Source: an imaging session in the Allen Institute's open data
# Quick to fall, slow to build: VIP cells in a mouse that runs and brakes

Familiar pictures are known to suppress the VIP interneurons of mouse visual cortex. One might expect suppressed cells to say little about what is on the screen. The twenty VIP cells recorded here said a good deal. They fired mainly in the blank gaps between flashes, yet how much each cell fired depended on which picture was being repeated. That level took about seven seconds to build and less than two to collapse.

Running worked in a similarly lopsided way. This mouse ran most of the time and braked hard when the picture changed. Stops turned the cells down within a second. They took two to three seconds to get halfway back, and longer if the mouse set off at a sprint, because many of them preferred a trot. During stops even their best-known response, the ramp that follows a missing picture, nearly vanished.

## The cells and the experiment

VIP cells are inhibitory neurons named for the vasoactive intestinal peptide they make. Other work shows that they mainly inhibit somatostatin interneurons, which inhibit the dendrites of excitatory pyramidal cells and also inhibit VIP cells in return. Active VIP cells can therefore release pyramidal cells from inhibition. Running recruits them, whereas high-contrast patterns tend to favour their somatostatin rivals (Millman et al., 2020, PMC7591255). Only the VIP side of this contest was recorded here.

The mouse was a six-month-old female whose VIP cells made the calcium indicator GCaMP6f. A two-photon microscope imaged three areas at once, about 11 times a second. Eight cells lay in primary visual cortex (V1), seven at a depth of 175 µm and one at 270 µm. Nine lay in the lateromedial area (LM) at 175 µm, and three in the anterolateral area (AL) at 265 µm.

For an hour, natural pictures flashed for 250 ms each, separated by 500 ms of grey. One of eight pictures repeated until it changed to another, and a lick within 750 ms of the change earned water. The mouse had seen these pictures in 45 earlier sessions. On 174 occasions a flash was left out. Five minutes of grey screen came before and after the task, and ten passes of a 30-second film ended the session.

"Activity" below means fluorescence above a cell's quiet baseline, with the glow of the surrounding tissue removed, as a percentage of its resting brightness. That brightness is largely background, so the percentages understate the true changes. A nearly silent cell reads 2–3%. Differences are given in percentage points, with standard errors where shown. Faint screen light in the recordings confirmed the stimulus timing to within one imaging frame.

## Each picture sets a different level of activity

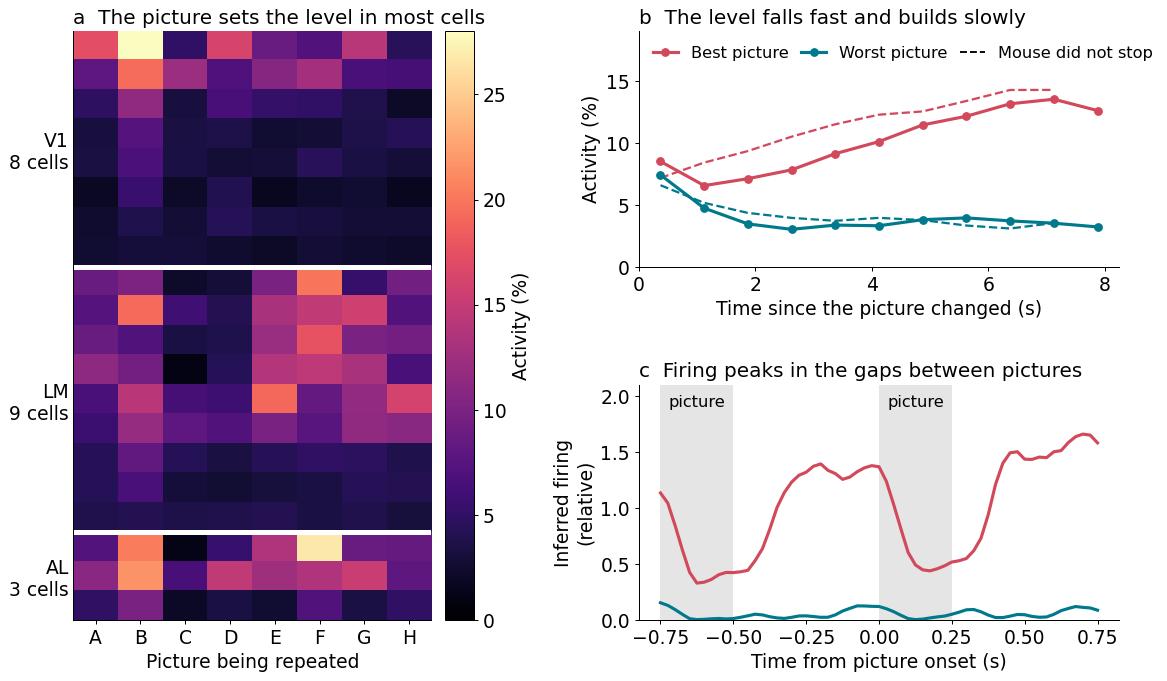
The cells showed the rhythm already described for familiar pictures (Garrett et al., 2020, PMC7043888). Fourteen of the twenty climbed during each grey gap, peaked within about 0.1 s of the next picture's arrival and then fell.

This rhythm was a ripple of just over one point on top of something much larger. While the mouse ran, 15 cells held a level that depended on the picture being repeated (panel a, one row per cell). With each cell's best and worst pictures chosen in one half of the session and measured in the other, the twenty cells averaged 13.0% for the best and 3.7% for the worst. One AL cell sat at 27% for one picture and 1% for another. Preferences were stable, with a median correlation of 0.83 between the two half-hours.

Six of the eight V1 cells were clearly most active for the same picture, while the LM cells divided among several. Once a picture had repeated a few times and the mouse was running, the cells together identified it from a single flash and its gap 55% of the time in held-out stretches of the session. Chance was 12.5%, and the best of 200 shuffles reached 17%. On the first two flashes after a change they managed only 14–18%.

Behaviour did vary with the picture. The V1 favourite came with slower running and a pupil about 3% wider. But running, pupil, gaze, licking and brain movement together identified the picture only 18% of the time, and discounting them left the cells at 55%. The surrounding glow, which includes stray screen light, identified it 42% of the time. Its best-to-worst difference, however, was one point against nine in the cell bodies, and the cells still scored about 50% in the gaps, when the screen was grey.

Even the best picture interrupted firing. Firing inferred from the calcium signal was three times higher late in the gap than 0.1–0.3 s after the picture appeared (panel c). The preference therefore probably reflects how deeply, and for how long, each picture inhibits a cell. A picture that strongly drives nearby somatostatin cells could keep a VIP cell quiet through the whole gap, while another lets it escape. An excitatory rebound specific to each picture would also fit.

## The level collapses in two seconds and builds over seven

When the screen switched to a cell's worst picture, activity fell from 7.4% on the first flash to 3.5% on the third and stayed there (panel b above). When it switched to the best picture, activity first dipped to 6.6%. It then climbed flash by flash to 13.5% at the tenth, about seven seconds after the change.

The mouse usually stopped at a change, so this climb might simply be recovery from stopping. It was not only that. Across the 63 changes that the mouse ran straight through, the dip disappeared but the slow climb remained, from 7.2% to 14.3%. That estimate rests on only about seven such changes per cell.

The indicator is also unlikely to be the whole cause. In the ten cells most affected by stopping, responses to a missing picture decayed by half in 0.2–0.8 s. Their inferred firing grew about fourfold between the second and eighth flash of the best picture.

A VIP cell's activity thus reflects both which picture is present and how long it has been there. One guess is that the inhibition recruited by a picture adapts with repetition. Where it is weak to begin with, the VIP cell gradually escapes, suppresses its somatostatin rivals and escapes further. Where it is strong, the cell never gets started.

## Braking and picture changes lower activity, with or without water

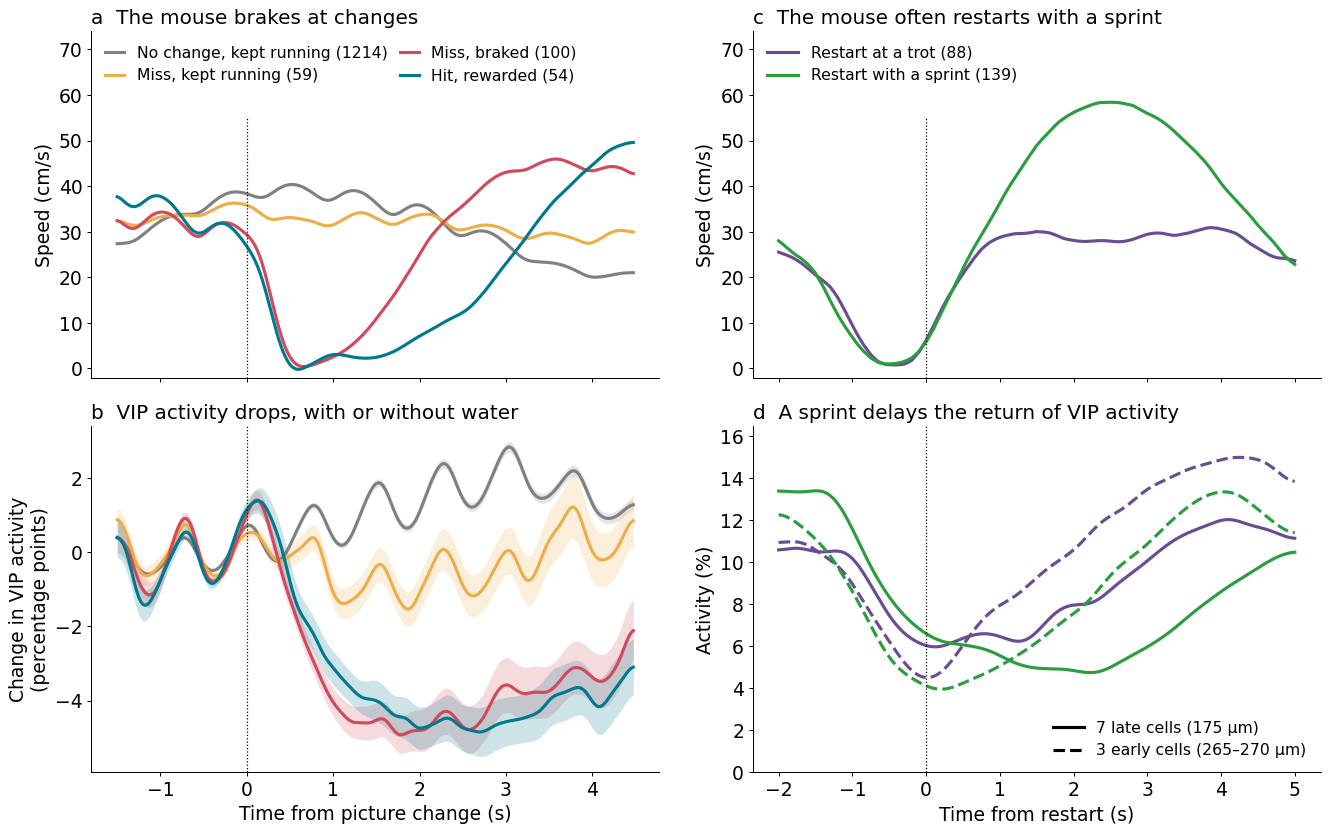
By its licks, this mouse was a poor performer. It caught 71 of 292 changes (24%) and licked at 5 of 42 sham changes (12%). Its legs told a different story. When running, it braked at 68% of real changes and only 5% of sham ones, halving its speed in a median of 0.27 s. On 68 of its 221 misses it licked just too late, between 0.75 and 1.5 s. Many misses were evidently changes that it had seen.

These trials separate stopping from reward (panels a and b). About two seconds after a rewarded hit, VIP activity had fallen from 8.4% to 3.7%, a drop of 4.8 ± 0.6 points. After a miss with braking and no water, the drop was the same, 4.8 ± 0.5. It was still 4.3 points on the 35 such misses with no lick at all. When the mouse missed the change and kept running, activity fell only 0.8 points. With no change and no stop, it rose 1.2.

Taking all these events together with stops made in the absence of a change, braking accounted for a fall of 3.5 ± 0.3 points and the change itself for 2.4 ± 0.4. Reward accounted for 0.1 ± 0.7, indistinguishable from nothing. The brain shifts when the mouse stops, and allowing for that movement left about two points each for braking and the change. Both effects held in each third of the session, although the mouse braked at only 39% of changes in the last twenty minutes, against 85% earlier.

Fourteen cells fell significantly with braking. Three weakly active cells gave a brief rise of one to two points at changes, but no cell clearly rose after water arrived. That contrasts with the cortex-wide activation of VIP cells by reward during early learning of an auditory task (Szadai et al., 2022, PMC9683790). Long training may have made the water too predictable, or the stop may have masked a small response.

The braking effect probably reflects loss of a drive that accompanies running. The change effect may need no special change detector. Cells that dislike the new picture fall quickly and cells that prefer it rise slowly, which is enough to make the population dip.

## Many cells prefer a trot, and a sprint delays their return

The population followed a stop closely, reaching the midpoint of its fall about 0.6 s after the legs did. Restarting was different. Across 306 restarts, typically after a stop of about a second, speed was halfway up at 0.6 s and the pupil at 0.8 s. VIP activity took 3.0 s to get halfway to its level at five seconds. The delay was similar, 2.8 s, with no picture change nearby.

Part of this delay went with the way the mouse ran. It often left a stop at a sprint and eased off about three seconds later, and faster running did not mean more activity. Once a run had lasted three seconds, and allowing for the picture, the population averaged 9.4% at 15–30 cm/s and 7.0% above 45 cm/s. A gap of 1.5 points remained after allowing for the time since the last stop and change. Seven cells clearly preferred the trot. One AL cell preferred the sprint. Accordingly, the population was halfway back at 2.4 s after 88 restarts at a trot, but at 3.4 s after 139 restarts at a sprint (panels c and d above).

The ten cells most affected by stopping came back in a repeatable order, which correlated at about 0.9 between alternate restarts and between session halves. Two AL cells and the deep V1 cell were halfway back at 2.0–2.4 s. The other seven, in V1 and LM, took 3.0–4.1 s. These late cells tended to be the ones that preferred a trot, and in a sprint they kept sinking for two seconds after the legs had restarted. All three early cells lay at 265–270 µm and all seven late ones at 175 µm. With so few cells, and depth largely tied to area, this only hints at a difference between depths.

Cholinergic axons in visual cortex signal whether a mouse is moving more than how fast (Yogesh and Keller, 2024, PMC11281783), which makes them a plausible source of the drive. They would not by themselves explain the slow return or the preference for a trot. On a blank screen the cells were halfway back in under two seconds, although the mouse also accelerated harder there. Part of the delay may be the time VIP cells need to overcome inhibition that every flash renews.

## The response to a missing picture depends on running

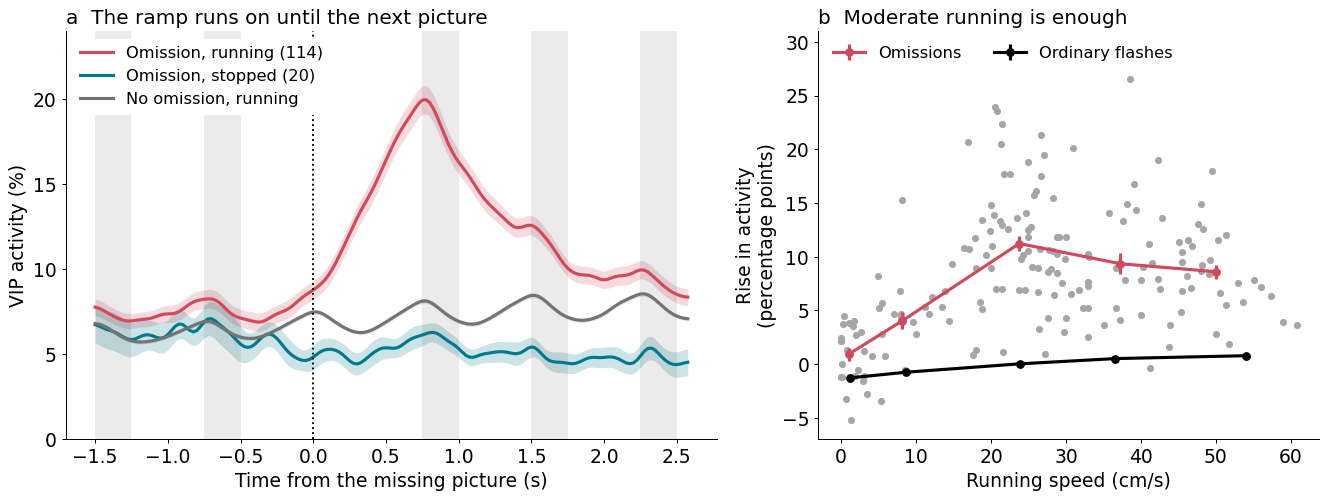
When a flash was omitted, the climb that normally ends with the next picture carried on. Fifteen cells responded: all nine in LM, four of eight in V1 and two of three in AL. The population reached half its peak 0.3 s after the picture was due and peaked at 0.78 s, just as the next one arrived. Three cells, one in each area, supplied half of the summed response.

The ramp was 10.4 ± 0.5 points on 114 omissions during running and 0.9 ± 0.6 on 20 omissions during stops. Activity was already sinking during stops, so the fairer comparison is with ordinary flashes in the same state. That gives 10.0 points against 2.2. A response survived, as Garrett and colleagues found in stationary mice, but at about a fifth of its running size.

Pupil size did not explain the loss. On 14 stopped omissions the pupil was within its running range, and the ramp was still only 1.0 point. Licking is harder to exclude because it accompanied most stops, although the four stopped omissions without licks showed no ramp either.

The ramp was largest at 15–30 cm/s (panel b), and it recovered quickly. Omissions within 1.5 s of a restart already gave 8.8 points, at a time when activity between ordinary flashes was still low. This suggests that the running drive returns promptly and the pictures keep it from showing.

The VIP omission response has been reported to carry no information about the missing picture (Najafi et al., 2025, PMC11787536). Here activity at the peak identified the picture 46% of the time. But it already did so 41% of the time as the ramp began, and the rise alone managed only 19%. A largely unspecific ramp sat on top of a picture-specific level.

The simplest mechanism is release from inhibition, which reveals whatever excitation is present: much during running and little during a stop. Electrical recordings in this task likewise show visual cortical firing ramping straight through the moment of omission (PMC12094227). Nothing here requires the cells to predict the picture, though a prediction is not ruled out.

## Activity triples when the pictures end

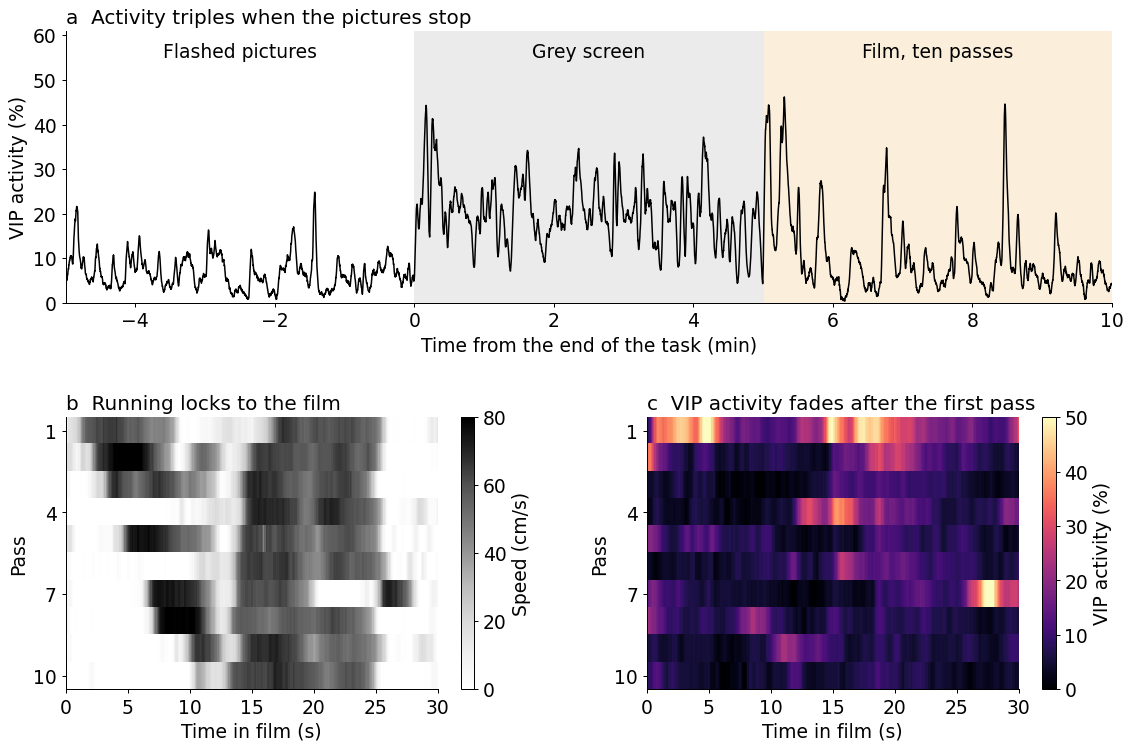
When the pictures ended, activity rose within about two seconds and stayed high for the whole five minutes of grey (panel a). It averaged 6.8% in the last two minutes of the task and 21.1% in the next two. Nineteen cells rose, twelve of them by more than in any comparable shift during the task. The mouse ran faster on grey, but at similar speeds the contrast held, 7.3% against 24.6%, and the pupil was slightly smaller. The start of the task had the opposite effect, taking activity from 14.8% to 8.2%.

The peak of the omission ramp during running, about 20%, was close to the sustained level after the task, though above the level before it. The grey screen may therefore act like a lasting omission. A brief surprise signal would not be expected to last five minutes. The continued absence of inhibition would.

The match was loose cell by cell. The V1 cell with the largest ramp peaked near 50% at omissions but averaged only 10–20% on grey. Three cells with no omission response rose from 2–4% to 10–30% after the task, and they had been quiet on the grey screen before it. They may have been rebounding from an hour of suppression. Slow drift in focus could also have made them easier to see by the end, although it cannot explain the abrupt step.

## The film steers the mouse while the VIP response fades

The film offered no reward, yet the mouse ran to its timing (panel b above). On every pass after the first, it broke into a run between 12.8 and 14.4 s. On nine of ten passes it pulled up between 24.8 and 25.9 s. Speed profiles correlated at 0.45 between passes, beyond all 2,000 time-shifted controls. Perhaps particular scenes triggered the braking it had learned for picture changes.

Any cell that follows running would therefore look tuned to the film. Fourteen cells repeated their pattern reliably across passes. Twelve did so once running and pupil were discounted, so much of the pattern was probably visual.

The size of the response did not repeat (panel c). The population averaged 26% on the first pass, 11% on the second and 8.5% over the last nine. All twenty cells were above their later average on the first pass. One AL cell that averaged 5% during the task averaged 82%. In the stretch from 17 to 24 s, where the mouse ran at about 60 cm/s on both the first and last passes with a similar pupil, activity fell from 31% to 7%. The cells could still respond strongly, reaching 50% on the seventh pass when the mouse ran at a point where it usually stopped.

Novel pictures are known to excite VIP cells (Garrett et al., 2020). The mouse had probably seen this film in earlier sessions, but the first pass may have acted as a fresh stimulus after an hour of the same eight pictures. That pass was also only modestly above the 20% of the preceding grey screen, so the high state may simply have taken time to wear off. This transition happened only once, so the two cannot be separated.

## What the circuit appears to do

In this one mouse, VIP activity was high when the animal had been running at a moderate pace for some seconds and the screen was blank or had been repeating a picture that the cell tolerated. Stops and picture changes cut it quickly. Activity just before a change did not distinguish hits from misses (9.2% against 8.6%), so there is no evidence that it governed performance.

If these cells release pyramidal cells from inhibition, that release would build during steady running through an unchanging scene, differ from picture to picture, and reset whenever the mouse stopped. This is a hypothesis, and other work shows that running can also strengthen somatostatin responses to large stimuli (Dipoppa et al., 2018, PMC5946730). Testing it would take somatostatin and pyramidal cells recorded alongside the VIP cells.

